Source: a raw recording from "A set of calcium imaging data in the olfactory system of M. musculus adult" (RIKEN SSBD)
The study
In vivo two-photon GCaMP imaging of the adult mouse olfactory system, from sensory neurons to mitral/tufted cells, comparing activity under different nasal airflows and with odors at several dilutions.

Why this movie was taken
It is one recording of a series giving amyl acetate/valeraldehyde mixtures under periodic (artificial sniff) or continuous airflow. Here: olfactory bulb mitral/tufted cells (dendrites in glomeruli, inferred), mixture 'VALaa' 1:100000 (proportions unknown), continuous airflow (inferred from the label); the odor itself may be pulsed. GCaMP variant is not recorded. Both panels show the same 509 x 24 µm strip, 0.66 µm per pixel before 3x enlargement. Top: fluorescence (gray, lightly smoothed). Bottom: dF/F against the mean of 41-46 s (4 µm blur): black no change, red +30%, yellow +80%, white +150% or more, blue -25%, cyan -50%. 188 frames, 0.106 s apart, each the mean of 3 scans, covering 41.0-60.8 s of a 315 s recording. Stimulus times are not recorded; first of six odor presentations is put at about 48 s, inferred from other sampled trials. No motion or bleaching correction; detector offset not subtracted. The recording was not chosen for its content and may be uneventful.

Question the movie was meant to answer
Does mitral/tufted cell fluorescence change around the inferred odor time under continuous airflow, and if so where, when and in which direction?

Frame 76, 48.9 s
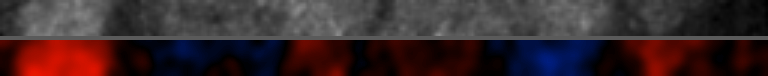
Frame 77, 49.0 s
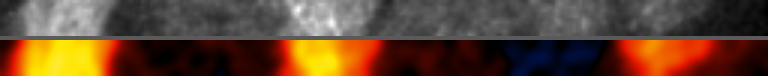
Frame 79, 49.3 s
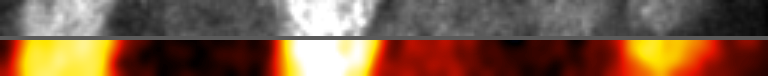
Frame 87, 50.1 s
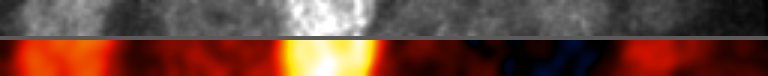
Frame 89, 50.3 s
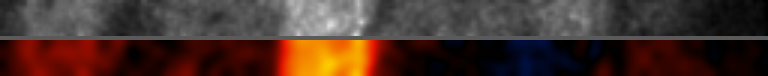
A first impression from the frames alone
Three separated glomeruli respond in two matched waves about 0.6 s apart under airflow labelled continuous. Seen: all three rise at 48.9-49.3 s, dip near 49.6-49.7 s and rise again by 49.8-49.9 s. The bright glomerulus between the middle and far responders stays near its mean, so a whole-field focus shift is a poor explanation. Known: without imposed sniffs, receptor input should lose its rhythmic drive. Inference: odor pulsing, leftover breathing flow, or a network rhythm unmasked by strong drive could make the waves. If odor at the nostril was steady, this would be a rhythm generated in the nose or bulb.

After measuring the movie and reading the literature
Two odor waves probably reflect two odor pulses
Three odor-sensitive spots in the mouse smell center brighten twice, about 0.6 s apart, under supposedly steady airflow; because the same pair appears in all four recordings compared, two of them with sniff-like airflow of that period, the odor was probably delivered in two pulses, though no odor trace is available to prove it.

What cannot be settled comes first. No odor, valve or breathing trace comes with this recording, and only the first of six presentations can be seen, so the cause of the two waves is inferred. An oscillating drive fits the traces as well as two odor pulses.

The waves themselves are real. Mitral and tufted cells carry odor signals out of the glomeruli of the olfactory bulb. In the main movie 3 of 3 responding glomeruli brighten, dip and brighten again, 0.59-0.64 s apart. Their dips exceed the largest of 26 off-odor windows, while three non-responding regions show none above noise. Every testable small block of the two unsaturated glomeruli dips (18 of 18 and 12 of 12). The saturating middle glomerulus is weaker evidence, and it peaks about 0.1 s late. Movement is below one enlarged pixel and no frame is duplicated. Averaging three scans should blunt a 0.6 s wave rather than create one; aliasing cannot be tested without the raw scans.

The pair appears in 4 of 4 recordings, two with continuous and two with periodic airflow. Its interval matches the 0.60 s artificial sniff. Off odor, the 1.67 Hz rhythm explains at most 13% of variance under continuous flow and 40-95% under periodic flow. Injected rhythms of 6% amplitude would have been detected in the two unsaturated glomeruli. Under continuous flow the pair therefore comes with odor, not as an ongoing rhythm.

The simplest account, at about 80%, is that the protocol delivered two odor pulses at the sniff period into a steady airstream. Several measurements do not favor it. The fall into the dip is as fast as the final fall in only 1 of 6 continuous cases. The second rise is slower than the first in 6 of 6. In the two unsaturated glomeruli the dips are shallower than under periodic flow. These fit pulses only with indicator decay, adaptation or an incomplete odor gap. The oscillating model needs almost complete modulation and gives inconsistent periods, so it largely imitates two pulses, but it is not excluded. Leftover breathing acting only during odor also remains possible.

The probable source article, a 2017 Neuron paper on mechanosensory phase coding, was not found in the open literature. The nearest paper opened shows mouse mitral and tufted cells coupling to odor pulses at nearly constant flow. Continuous odorless flow gave no slow bulbar rhythm in rats. If odor was pulsed, little here is new beyond an example in three glomeruli. An odor-sensor trace at the nostril would decide.

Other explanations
1. Rhythm generated in the nose or bulb while odor is steady (about 8%). For: no odor trace; an oscillating drive fits as well as two pulses; the absence of an off-odor rhythm does not exclude one that needs odor drive. Against (inference): it would need the sniff period by coincidence, near-complete modulation, and the same phase from odor onset in 2 of 2 continuous recordings.

2. Leftover breathing flow or incomplete flow control (about 9%). For: breathing was not recorded; weak flow modulation might matter only when odor is present. Against: no 1.67 Hz signal off odor in 2 of 2 continuous movies with a measure that would detect dF/F 0.06 in A and C; the same phase from odor onset in both.

3. Motion, focus, averaging or display artefact (about 2%). Against: three non-responding regions show no dip, shift is 0.6 px or less, no duplicated frames, and A and C are unsaturated. Aliasing is not testable here.

4. Mislabelled airflow (about 1%). Against: 2 of 2 continuous movies lack the off-odor rhythm plain in 2 of 2 periodic ones.

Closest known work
Nearest: PMC9145232 (passages read). Mouse mitral/tufted cells couple to 2-20 Hz odor pulses delivered under approximately constant flow. Same: pulsed odor can pattern output without flow changes. Differs: electrophysiology, natural breathing, recorded pulse timing, and only a subset of cell-odor pairs. If odor was pulsed here, what is left as new is only a calcium-imaging example in three glomeruli.

PMC3027679 (passages read): in rats, continuous odorless airflow produced no slow bulbar rhythm in 27 trials. Same: no off-odor rhythm. Differs: rat, field potentials, no odor pulses in that test.

PMC8127944 (passages read): glomerular mitral/tufted calcium follows plume fluctuations in awake mice. Differs: natural plumes, wide-field imaging.

PMC7378796 (passages read): sniff-locking is visible with GCaMP6f. Differs: breathing animals.

PMC13330860 (passages read): sniff-aligned theta in the human olfactory bulb. Closest to an intrinsic rhythm, but human and started by a sniff.

PMC6597857 (passages read): single artificial inhalations in mouse; no continuous-flow case in the passages seen.

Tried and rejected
- Lateral motion and duplicated frames: not found.
- Saturation: affects B only; the remaining B pixels still dip, but just 1 B block was testable in the main movie.
- Dip in non-responding regions: none above noise in the continuous movies. In periodic movie 14, N2 (0.39 vs 0.31) and the bright glomerulus (0.58 vs 0.43) do exceed theirs, so the pair is not confined to three glomeruli under periodic flow.
- Off-odor 1.67 Hz rhythm under continuous flow: not found; sensitivity checked by injection.
- Single adapting step: worse than two pulses by AIC 62-73 in 4 of 4 fits, but it cannot dip twice, so this says nothing about oscillators.
- Two pulses against an oscillating drive: no discrimination.
- My first claim that the mid fall matches the final fall: withdrawn as an argument; it holds in 1 of 6 cases.
- Dark right edge: copies the responders, perhaps scattered light (inference); not used as evidence.

